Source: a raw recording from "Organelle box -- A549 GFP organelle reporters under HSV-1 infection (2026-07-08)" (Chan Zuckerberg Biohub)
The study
Live human lung adenocarcinoma cells (A549), each well carrying one GFP-tagged organelle marker, are filmed uninfected or infected with mCherry-tagged herpes simplex virus 1 (MOI 3). For this marker there are 18 uninfected fields (wells A3, D3) and 32 infected fields (wells B3, C3).

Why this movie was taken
It is one uninfected control field, well A3, for comparison with infected wells. It was not chosen for what it shows and may be uneventful. Top left: GFP-TOMM70, mitochondrial outer membrane, a maximum projection that may not span the cells' whole depth. Top right: label-free phase, one plane. Bottom left: virus mCherry channel, one plane; no virus was added to this well. Bottom right: Hoechst (DNA), one plane. Spinning-disk confocal, 0.351 µm per pixel. Seven frames, at 0, 3, 6, 9, 12, 15 and 18 h after virus was added to the infected wells; cells can move, divide or detach unseen between frames. Fluorescence is reduced in size, shown at gamma 0.7 with fixed contrast, and the brightest parts can saturate. Bleaching, drift and focus are uncorrected. Fields of one well may overlap and are not independent replicates.

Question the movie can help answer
What do the mitochondria, nuclei and cell shapes of uninfected cells look like over 18 h, as a baseline for infected wells?

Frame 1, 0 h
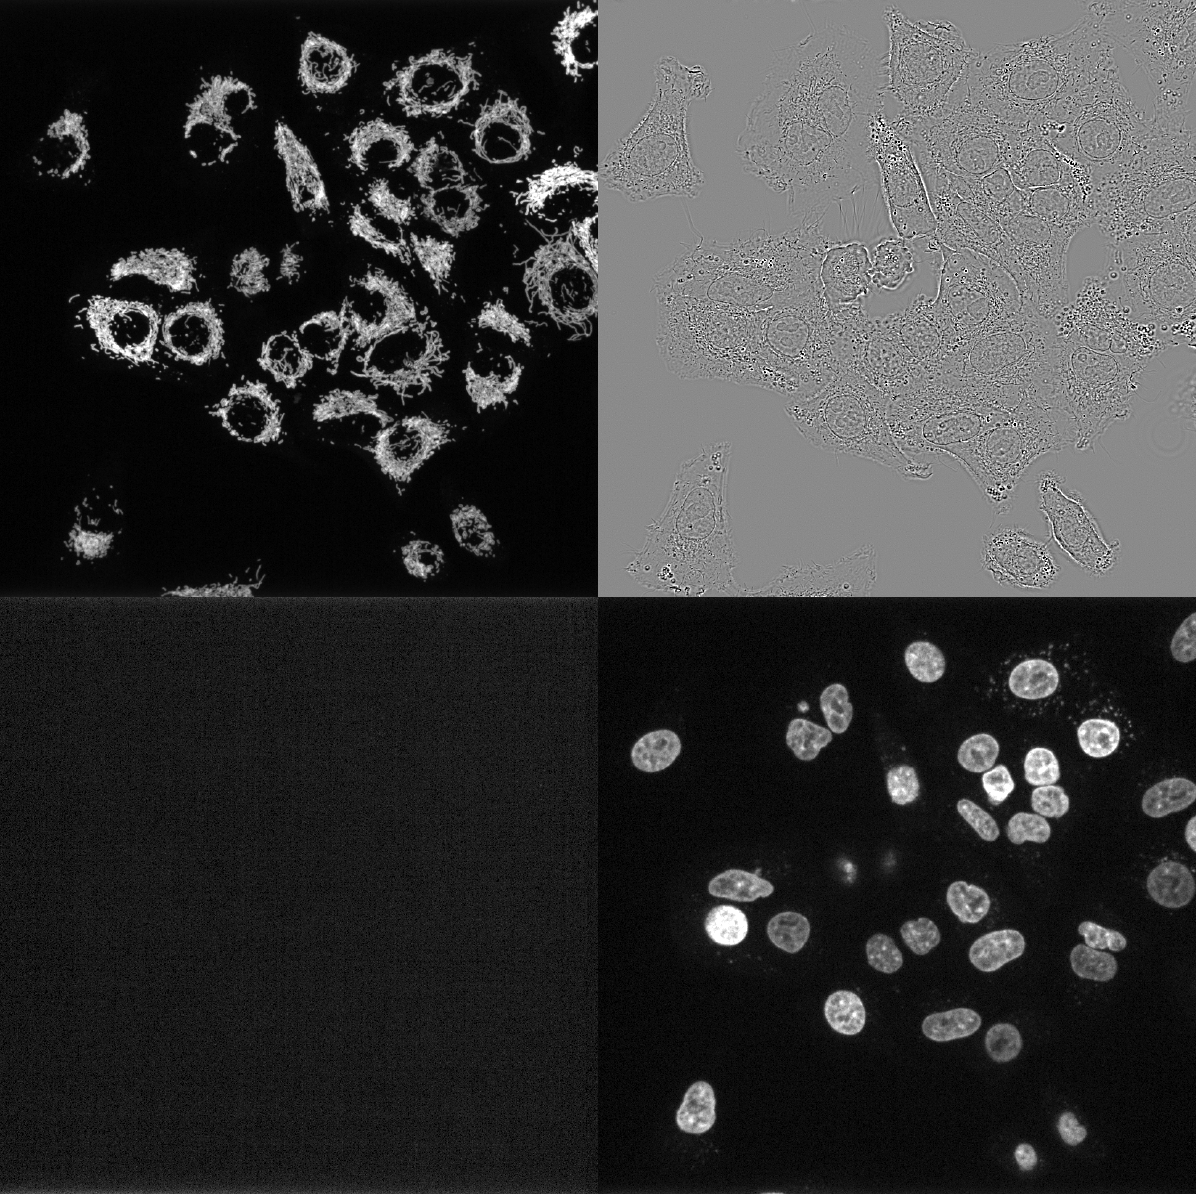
These A549 cells are lung adenocarcinoma cells that keep many epithelial habits, spreading on the substrate and gathering into islands. TOMM70 is an import receptor on the mitochondrial outer membrane, so its GFP tag outlines each cell's mitochondria. In mammalian cells generally, motors on microtubules position that network, while fusion and fission set tubule length. The experiment asks how HSV-1, which takes over the nucleus to replicate, alters this organisation; this well shows how far cells drift without virus.

At the start, most cells are spread and in interphase: their oval nuclei have textured chromatin with dark gaps, probably nucleoli, and none shows clear mitotic chromosomes. Mitochondria crowd around the nucleus as rings or one-sided caps, leaving much of the thin cytoplasm seen in phase nearly empty. Cells already differ, some carrying long, separate tubules and others shorter, denser ones, so neither form alone would indicate infection. Two adjoining cells in the island are rounded, with compact mitochondria and straight fibres, probably retraction fibres, on the bare substrate beside them. Each holds one small, blurred DNA mass of about 40 µm², against about 150 µm² for a typical interphase nucleus. They are probably daughters late in division with chromatin partly outside the single plane, though poorly attached cells could look similar. Cytoplasmic Hoechst specks near two nuclei could be dye in lysosomes or mitochondrial DNA.  The mCherry channel shows only background, as expected without virus.

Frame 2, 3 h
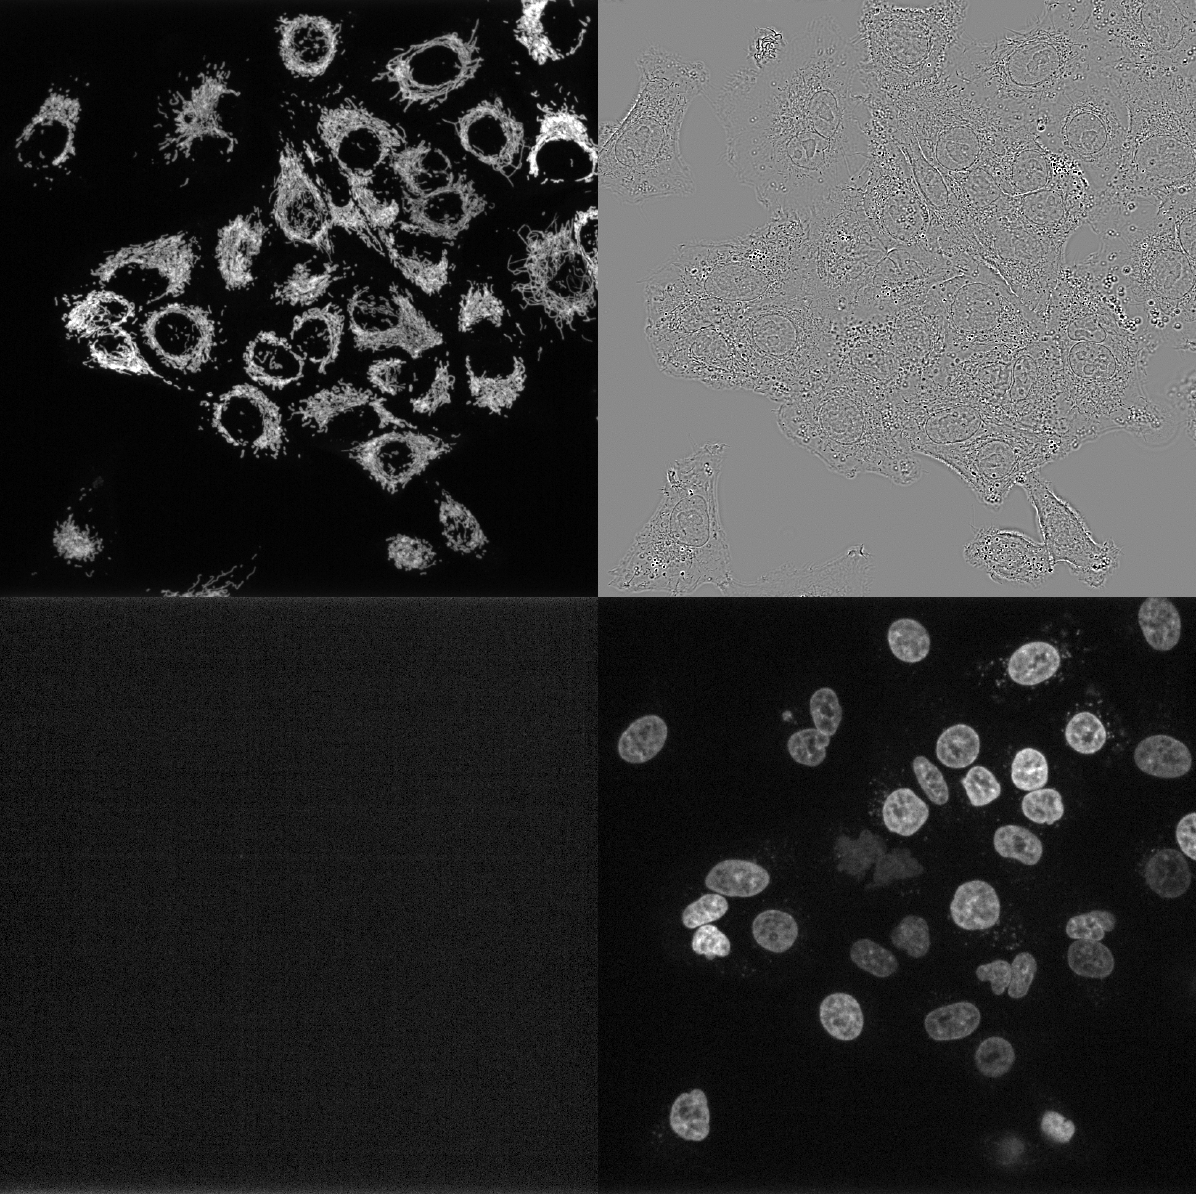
These uninfected cells are cycling and handing their mitochondria to daughters. Two nuclei have each been replaced by a close pair of smaller ones: the very bright round nucleus at the island's edge, which was probably in G2 or entering prophase, and a large oval one inside the island. Mitosis itself fell between frames. Each daughter has its own mitochondria, and in the second pair these form caps on the outer sides of the nuclei. The long tubules of that mother now look shorter, as expected from the Drp1-driven fission known in other dividing cells.

The two rounded cells have flattened and closed the gap beside them. Their lobed, dim nuclei and outward-facing mitochondrial caps favour recent daughters over poorly attached cells. Nearby, a spindle-shaped cell has spread, and its mitochondria now surround the nucleus; a neighbour has stretched, its tubules aligned lengthwise, probably along microtubules. Such remodelling therefore needs no virus.

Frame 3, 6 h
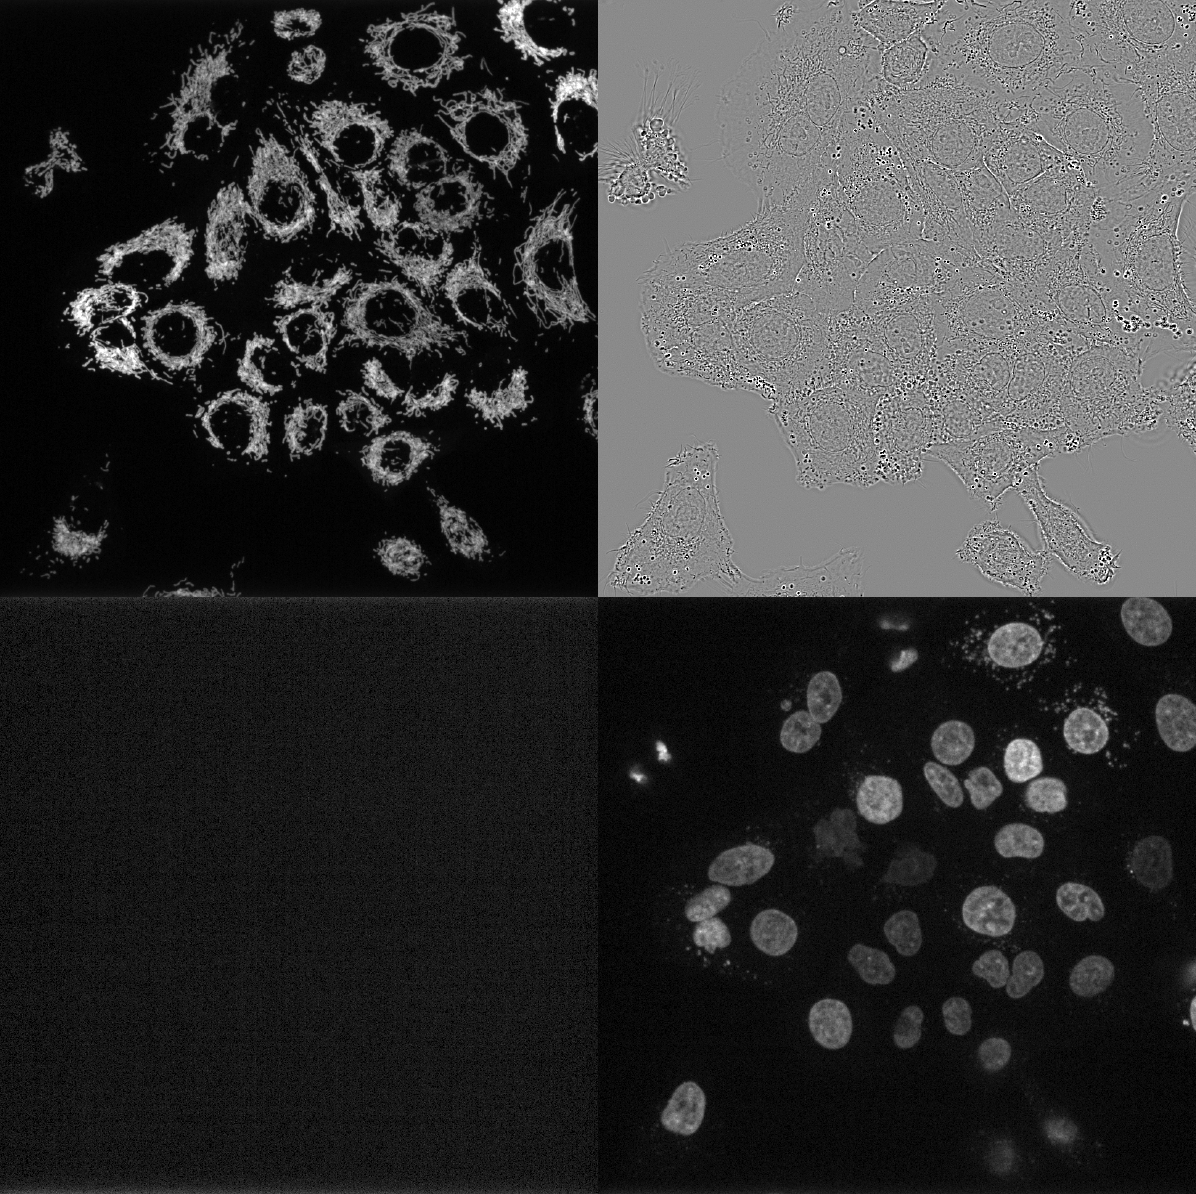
These uninfected cells keep dividing, and this frame catches two divisions at a late stage. The isolated cell beside the island has become two rounded, partly overlapping bodies holding small, very bright chromatin masses. Fine filaments left on the substrate are probably retraction fibres, which anchor rounding cells and guide re-spreading (PMC7614879). At the island's upper margin, another interphase nucleus has become two compact chromatin bars, each with its own cluster of short mitochondria. Both pairs are probably in telophase, with mitochondria already partitioned before chromatin decondenses. A third cell, low in the island, is further along: two small interphase nuclei replace one, each with its own mitochondria.

The long-tubule cell at the island's far side has elongated, and its looping network now runs lengthwise. The dim sister nuclei have moved apart; one is still lobed, while the other has become a nearly smooth oval. Their outlines are fairly clear, so poor Hoechst uptake or efflux probably explains the dimness better than focus does. Cytoplasmic Hoechst specks around two nuclei are more numerous than at 3 h, but around one of them no more numerous than at the start, so focus in the single plane may contribute.

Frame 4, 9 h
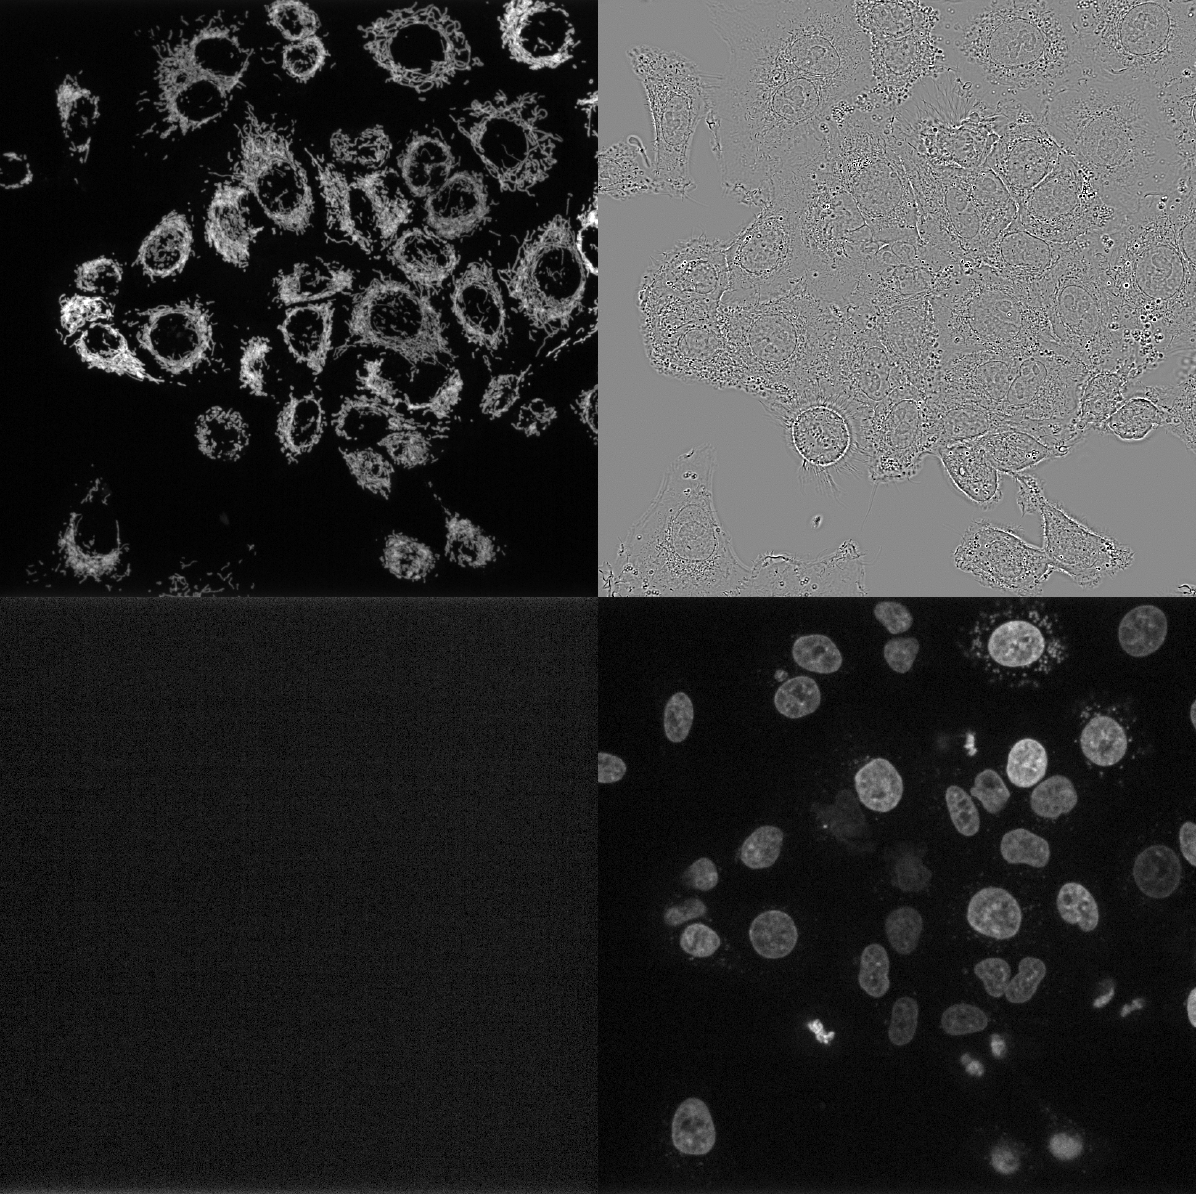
These uninfected cells are still proliferating, and this frame catches several mitotic stages. A cell at the island's lower margin has rounded up on retraction fibres: its large interphase nucleus is now an irregular bright chromosome mass, probably prometaphase or metaphase, and its mitochondrial ring has become short pieces around the periphery. In the upper island, another mitotic cell fringed by fibres shows one compact chromatin plate and, about 10 µm away, a faint blurred DNA mass, while its shortened mitochondria already form two lobes. It is probably in late anaphase or telophase, with one chromatin set outside the single plane, rather than at metaphase. On the island's right flank, one nucleus has become two chromatin bars, probably late anaphase or telophase, each with a mitochondrial cluster. A lower-edge cell shows a similar, probably later pair. At the left margin, two smaller nuclei replace a large oval one, so that division probably finished unseen.

Both pairs from 6 h now have decondensed nuclei, and the isolated daughters have separated and re-spread, supporting the telophase reading. Rounding and short mitochondria can therefore be normal mitosis. Away from divisions, the long-tubule cell has broadened again, its network encircling the nucleus.

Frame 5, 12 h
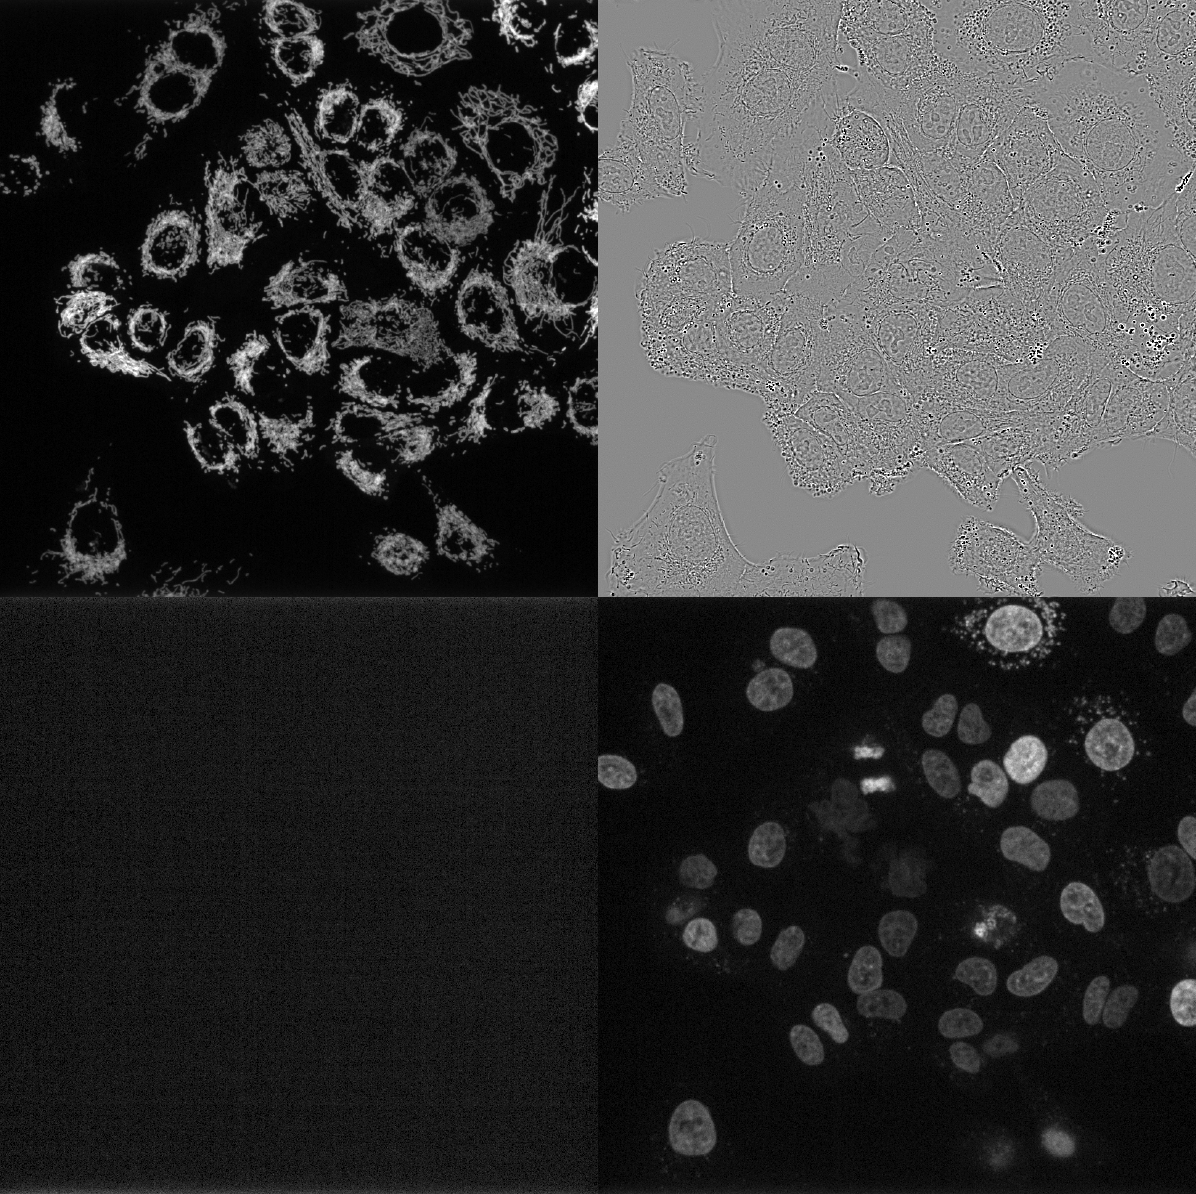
These uninfected cells complete the divisions seen at 9 h while others begin. The rounded lower-margin cell is now two flattened daughters with interphase nuclei and mitochondria curved around them, and the fibre-fringed mitotic cell of the upper island has become two nuclei, each ringed by mitochondria. Both telophase pairs, on the right flank and at the lower edge, have decondensed. Just below the new upper pair, a large interphase nucleus has become two parallel chromatin bars with separate mitochondrial clusters, probably late anaphase or telophase. Two more large nuclei, one at the left margin and one at the upper right, have been replaced by pairs, so those divisions passed unseen.

One central cell is harder to read: its large nucleus is now a patchy, partly bright mass, and its mitochondria fill the former nuclear space. Nuclear envelope breakdown in early mitosis is possible, but the cell stays flat, so nuclear damage cannot be excluded.

On the right flank, a non-dividing cell has shifted its mitochondria to one side and sent out long tubules, while Hoechst specks have increased around its nucleus. One of the two dim nuclei has become more deeply lobed, without virus; the other has changed little.

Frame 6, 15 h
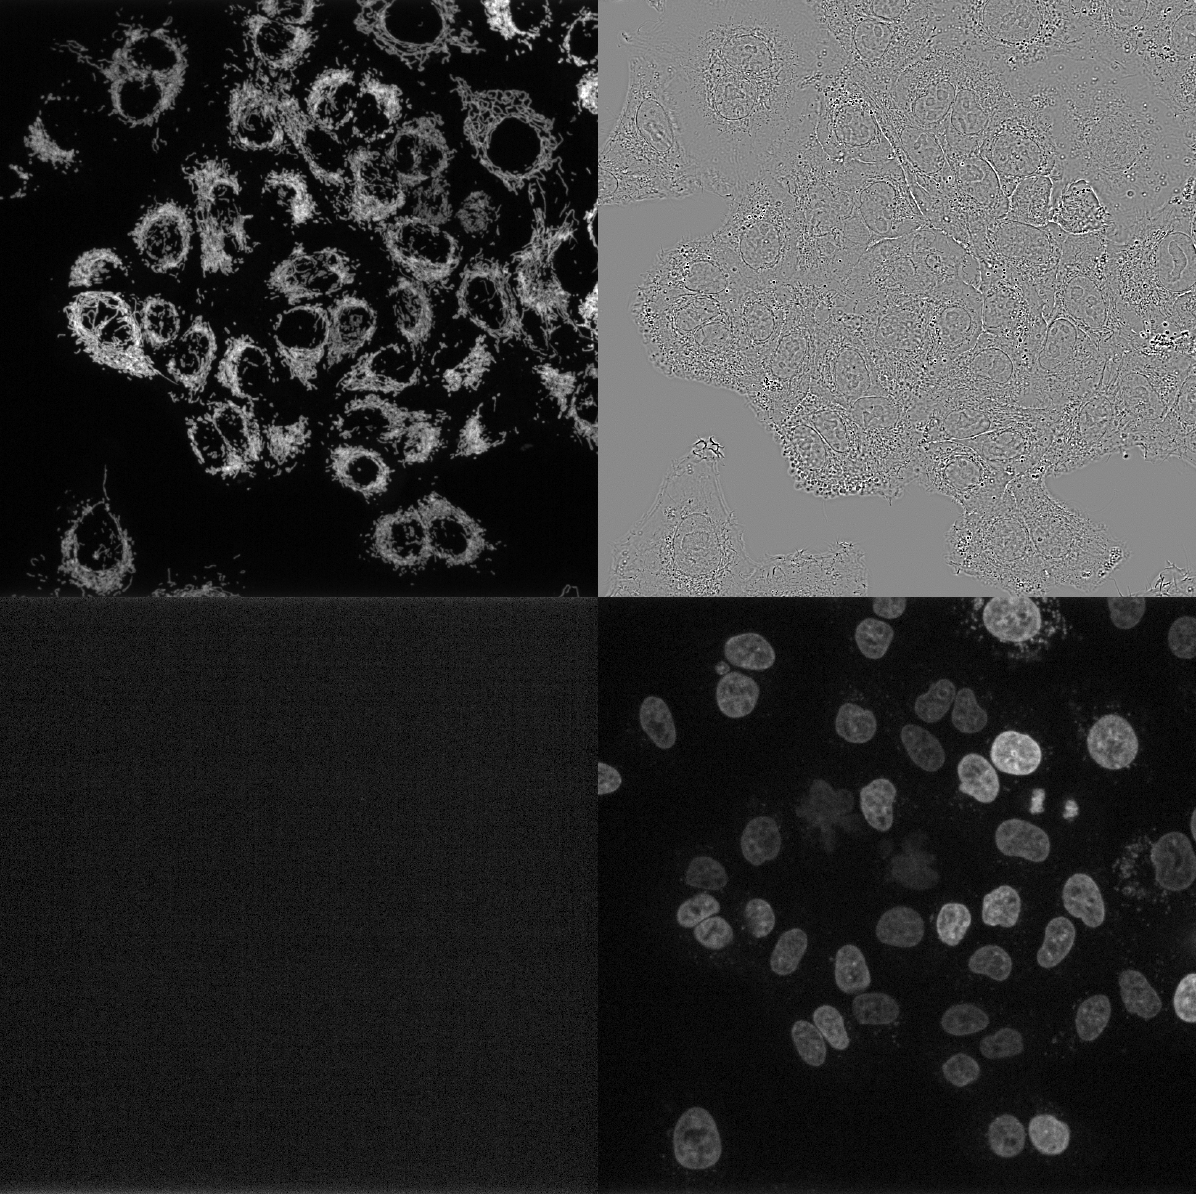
These uninfected cells are still dividing, and the hard-to-read central cell of 12 h has resolved normally. It is now two interphase nuclei, each with its own mitochondria, so its patchy chromatin was most likely early mitosis rather than the nuclear damage I could not exclude. The telophase pair in the upper island has decondensed, its daughters moving apart as mitochondria gather around or beside their nuclei. To their right, another interphase nucleus has become two compact chromatin bars in rounded bodies with separate, dim mitochondrial clusters, probably late anaphase or telophase.

At the left margin, two close nuclei now share one mitochondrial envelope crossed by long tubules. The daughters may overlap, or they may share one cytoplasm after incomplete cytokinesis; phase shows no clear boundary to decide.

Below the island, two cells have flattened against each other and broadened their contact with it. The dim nuclei are now more sharply lobed, yet their cells remain spread, so this atypical shape persists without virus.

